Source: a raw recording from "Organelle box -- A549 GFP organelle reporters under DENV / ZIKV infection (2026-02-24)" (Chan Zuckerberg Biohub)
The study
Live human A549 lung adenocarcinoma cells, each well carrying one GFP-tagged organelle marker, were imaged in 3D every 6 h on a spinning-disk confocal. There were two uninfected wells, one with Dengue virus and one with Zika virus. Filming began a few hours after virus was added to the infected wells; no dose is given.

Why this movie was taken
It is one of 18 uninfected control fields for this marker (wells A1 and B1; this is A1), to set beside 8 Dengue and 9 Zika fields. It was not chosen for what it shows. Left: GFP-tagged MAP4, a microtubule marker, as a maximum projection that may not span the cells' whole depth. Right: label-free phase of the same field, one plane, reconstructed from brightfield. Four frames, at 0, 6, 12 and 18 h after the first; 0.352 µm per pixel. Contrast is fixed across the set; fluorescence is reduced in size, shown with gamma 0.7, and its brightest parts can saturate. Bleaching, drift and focus are uncorrected. Cells can move, divide or detach unseen between frames. Virtual-stain channels are not shown.

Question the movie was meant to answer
Without virus, how do the MAP4 pattern, cell shape and cell number look over 18 h, as a baseline for the infected wells?

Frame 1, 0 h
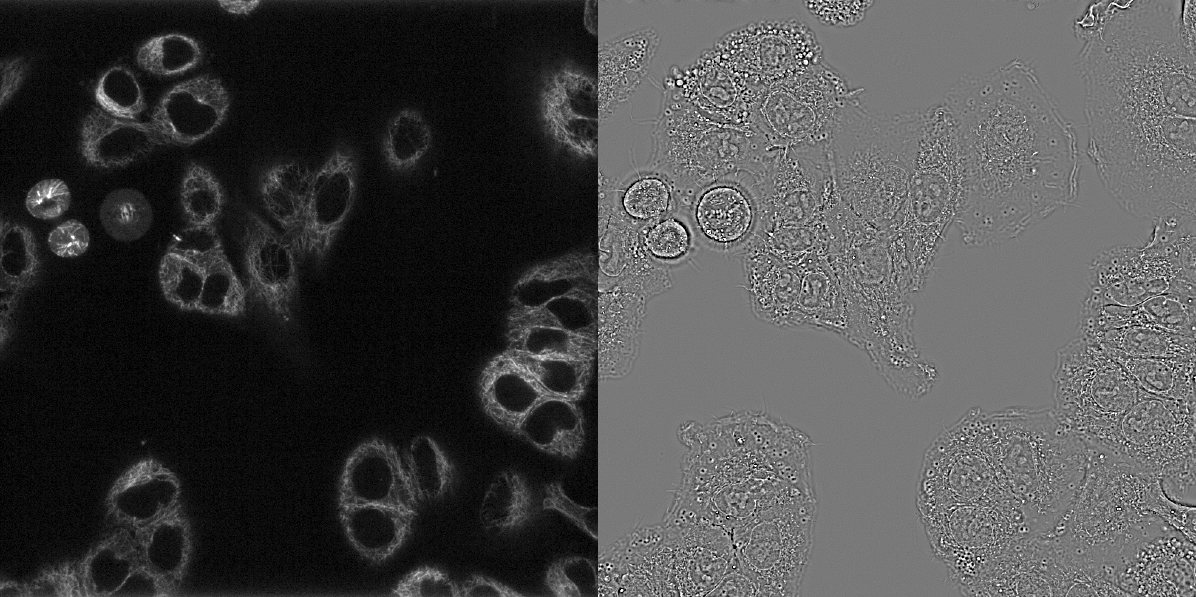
These A549 cells are lung-derived epithelial cells that grow in flat, cohesive islands. MAP4 binds along microtubules and helps stabilise them, so MAP4-GFP reports the tracks that position organelles, carry vesicles and, at division, form the spindle. In other work, flaviviruses such as Dengue and Zika remodel perinuclear membranes and cytoskeleton. This uninfected well shows what growth and time alone do, so later differences in infected wells can be judged against it.

At 0 h the population looks healthy and is cycling. Most cells are in interphase: MAP4 filaments form dense meshes around nuclei that exclude the protein. Phase shows broad, thin cell margins where MAP4 is faint or absent, probably because microtubules are sparse there or lie outside the projected depth. Labelling also varies between cells.

One rounded cell is in mitosis, its interphase array replaced by a compact spindle within diffuse, probably unbound MAP4; its exact stage is uncertain. Beside it, two smaller round cells carry thick, bright MAP4 bundles. They are probably sisters just out of division, rebuilding their arrays before spreading, though rounding from stress cannot be excluded. A short bright rod at the edge of a nearby cell may be a midbody. Open substrate leaves room for growth.

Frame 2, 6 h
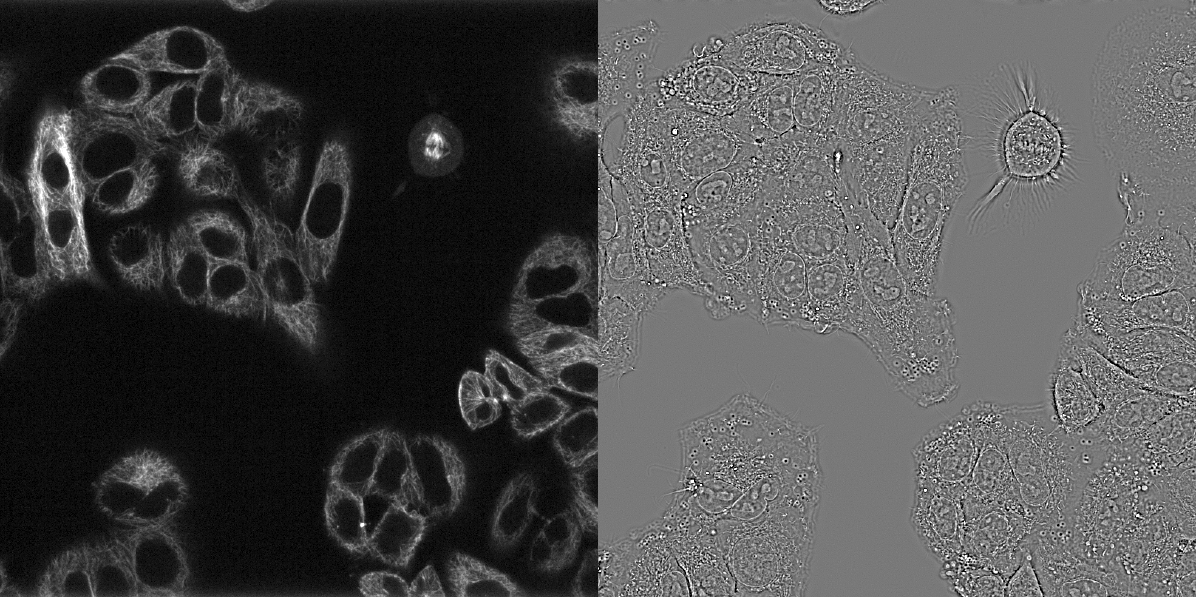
The population keeps cycling, and cells that had rounded up have respread into the island. The two small round cells and the neighbouring mitotic cell are gone. Near the pair's former position, two adjacent nuclei now sit in an elongated, strongly labelled body with long, parallel MAP4 bundles. These are probably the bright pair, which favours sisters completing division over stress rounding, though six unseen hours make identity uncertain. The mitotic cell has probably divided too, perhaps giving two of the new interphase neighbours.

The broad, flat cell beside this island has apparently entered mitosis. At its position a round cell holds a bright spindle amid diffuse MAP4, and phase shows a chromosome-like band across its middle, suggesting metaphase. Fine retraction fibres still tether it to the substrate, probably guiding respreading.

Bright spots between small cells in the right and lower islands may be midbodies. More nuclei now crowd the upper and lower islands, consistent with proliferation, although migration may contribute.

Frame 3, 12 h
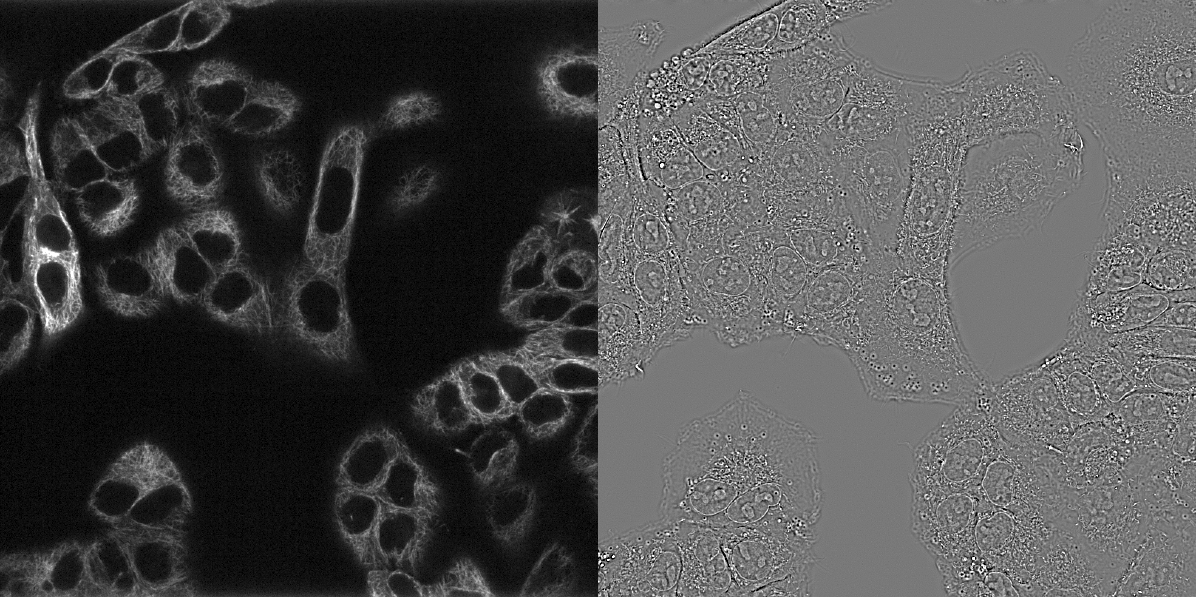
The isolated metaphase cell has most likely divided, and its daughters are helping to close the gaps between islands. Where it stood, phase now shows two broad, thin cells against the upper island's edge, each with only a faint MAP4 patch. Their centres, about 27 µm apart, line up with the earlier spindle axis, as sisters should. The patches are probably dim because these cells are so flat that the projection catches only part of their arrays. Six unseen hours leave room for neighbours having moved in instead. Lower down, the upper island's spreading margin now touches the right-hand island.

The small cells that shared possible midbodies in the right island have spread into ordinary interphase meshes, as expected if they had just divided. The strongly labelled pair still lies together but tapers into a long process, with dense MAP4 between its nuclei; whether it is two sisters or one binucleate cell is unclear.

Another cell is entering mitosis at the top of the right-hand island. Its interphase mesh has given way to diffuse MAP4 and a star-shaped aster, with a second bright focus about 10 µm away at the field's edge. These are probably the two spindle poles in prophase or prometaphase, before the cell has fully rounded. Elsewhere, filaments still surround the nuclei without obvious collapse, a useful uninfected baseline.

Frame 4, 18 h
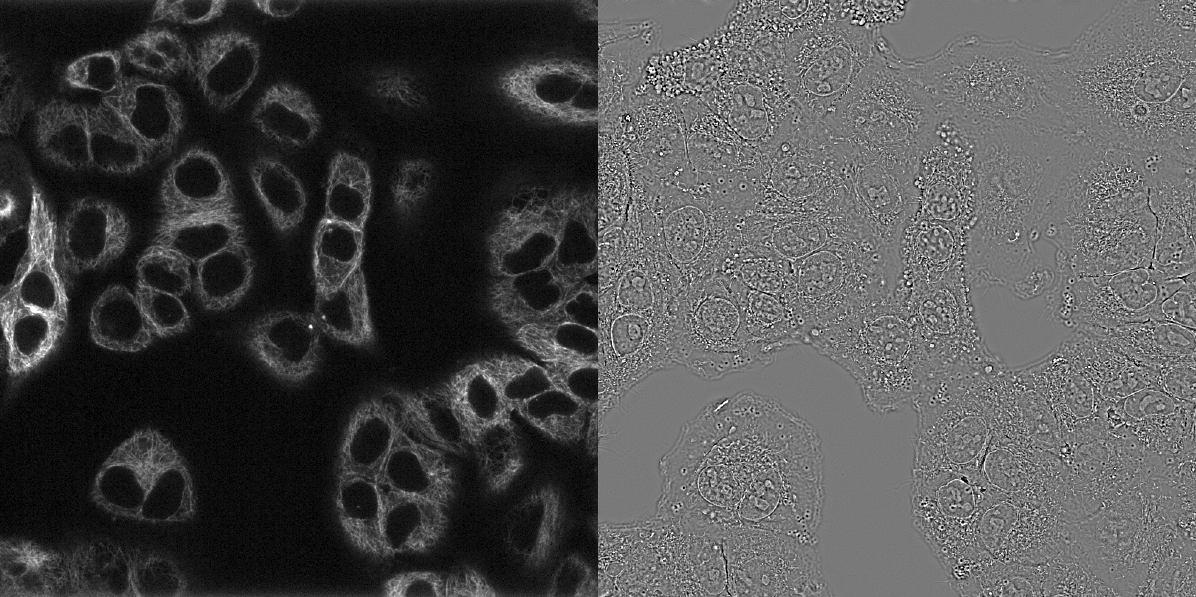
The population is still dividing and sealing its gaps. Where two cells formed a column on the upper island's edge, four smaller nuclei now lie. Two bright MAP4 dots about 5.5 µm apart straddle the border between the lowest two, in line with their nuclei, and fit the two arms of an intercellular bridge after cytokinesis. Dense MAP4 lies between the upper two. Both cells have probably divided, though the divisions went unseen and neighbours may have shifted in. The upper new nuclei are stacked along their tall mother's length, but the lower two lie obliquely across the column. In the right-hand island an interphase mesh now fills the place of the cell with the star-shaped aster, so that cell has probably left mitosis or been displaced. At the left edge, a bright MAP4 focus within a dim, diffuse cell may be a spindle pole.

The broad, flat cells now join the upper-right neighbour along a wide front, and the gap they help enclose has shrunk from roughly 2,200 µm² to 500–800 µm². Their MAP4 patches remain faint, as expected if they are very thin.

The strongly labelled pair and a two-nucleus cell near the lower island persist, the latter looking binucleate. Most cells keep open perinuclear meshes without obvious collapse, so arrays change shape considerably over 18 h without virus, probably through crowding and division.

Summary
MAP4-GFP follows the microtubule array as these epithelial cells cycle between a spread interphase form and a rounded mitotic one, while their islands expand. At 0 h most cells held perinuclear meshes; one round cell carried a compact spindle, beside two small round cells with thick bundles. By 6 h these three had apparently respread, while the broad, flat cell beside the upper island had rounded up, with a metaphase-like spindle and retraction fibres. By 12 h two broad, thin cells, probably its daughters, occupied its place, the upper and right-hand islands had met, and a cell in the right-hand island had replaced its mesh with star-shaped asters, probably entering mitosis. By 18 h four nuclei filled a column that had held two, a pair of midbody-like dots marked one junction, and the enclosed upper gap had shrunk to about a third or less of its 12 h area. Cells covered about 65, 69, 77 and 85% of the field in turn. Division probably supplied cells and spreading turned that supply into coverage, although the lower gap stayed open. No division was filmed from start to finish; each is inferred from before-and-after states.

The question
The movie answers this partly. Without virus, most cells kept filamentous, open MAP4 meshes around their nuclei in all four frames, with bundles mainly in the strongly labelled pair. Cells with mitotic arrays appear at 0, 6 and 12 h, and possibly at the left edge at 18 h; they were fully round at 0 and 6 h. Interphase cells ranged from flat to elongated and crowded. Clearly outlined nuclei rose from roughly 27 to 42, an approximate count that misses dim cells, and most of the rise came by 12 h. Cells crossing the field's edges and unseen events prevent a growth rate. No widespread rounding or detachment appears, though losses between frames could be missed. Faint patches in flat cells make brightness a poor measure of microtubule amount. Another field of the same well held several round mitotic cells at 18 h, so the number in one field is not a baseline. One field cannot show well-to-well variation or any viral effect.

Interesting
1. A cell at the top of the lower-left island clearly holds two nuclei from 6 to 18 h, with no visible boundary between them and dense MAP4 on the side facing open substrate. It is probably binucleate, perhaps after failed cytokinesis, with closely apposed sisters as the alternative (moderate confidence). Whether it gained the second nucleus during the movie is uncertain: at 0 h it shows one notched nuclear void of about 210 µm², larger than either later nucleus (about 130–170 µm²), which could be two overlapping nuclei. A membrane and DNA stain, with imaging every 5–10 minutes, would decide.

2. Division axis may follow cell shape in some cells. The isolated cell's probable daughters line up with its 6 h spindle, and the upper new pair in the column lies within about 10° of its tall mother's axis, but the lower pair lies nearly 60° off. In other cultured cells, spindles align with the interphase long axis despite rounding [PMC7521479]. The evidence here is mixed (low confidence, as neighbours could have shifted in and cells can move after dividing). Faster imaging, or division on narrow adhesive stripes, would test it.

3. The strongly labelled pair keeps thick, parallel bundles from 6 to 18 h. Excess MAP4 may bundle and stabilise microtubules, as neuroblastoma cells expressing EGFP-MAP4 form more bundle-filled protrusions [PMC10232483], though cell elongation could also align them (low to moderate confidence). Comparing bundling with MAP4-GFP level, tubulin staining and nocodazole resistance would separate these.

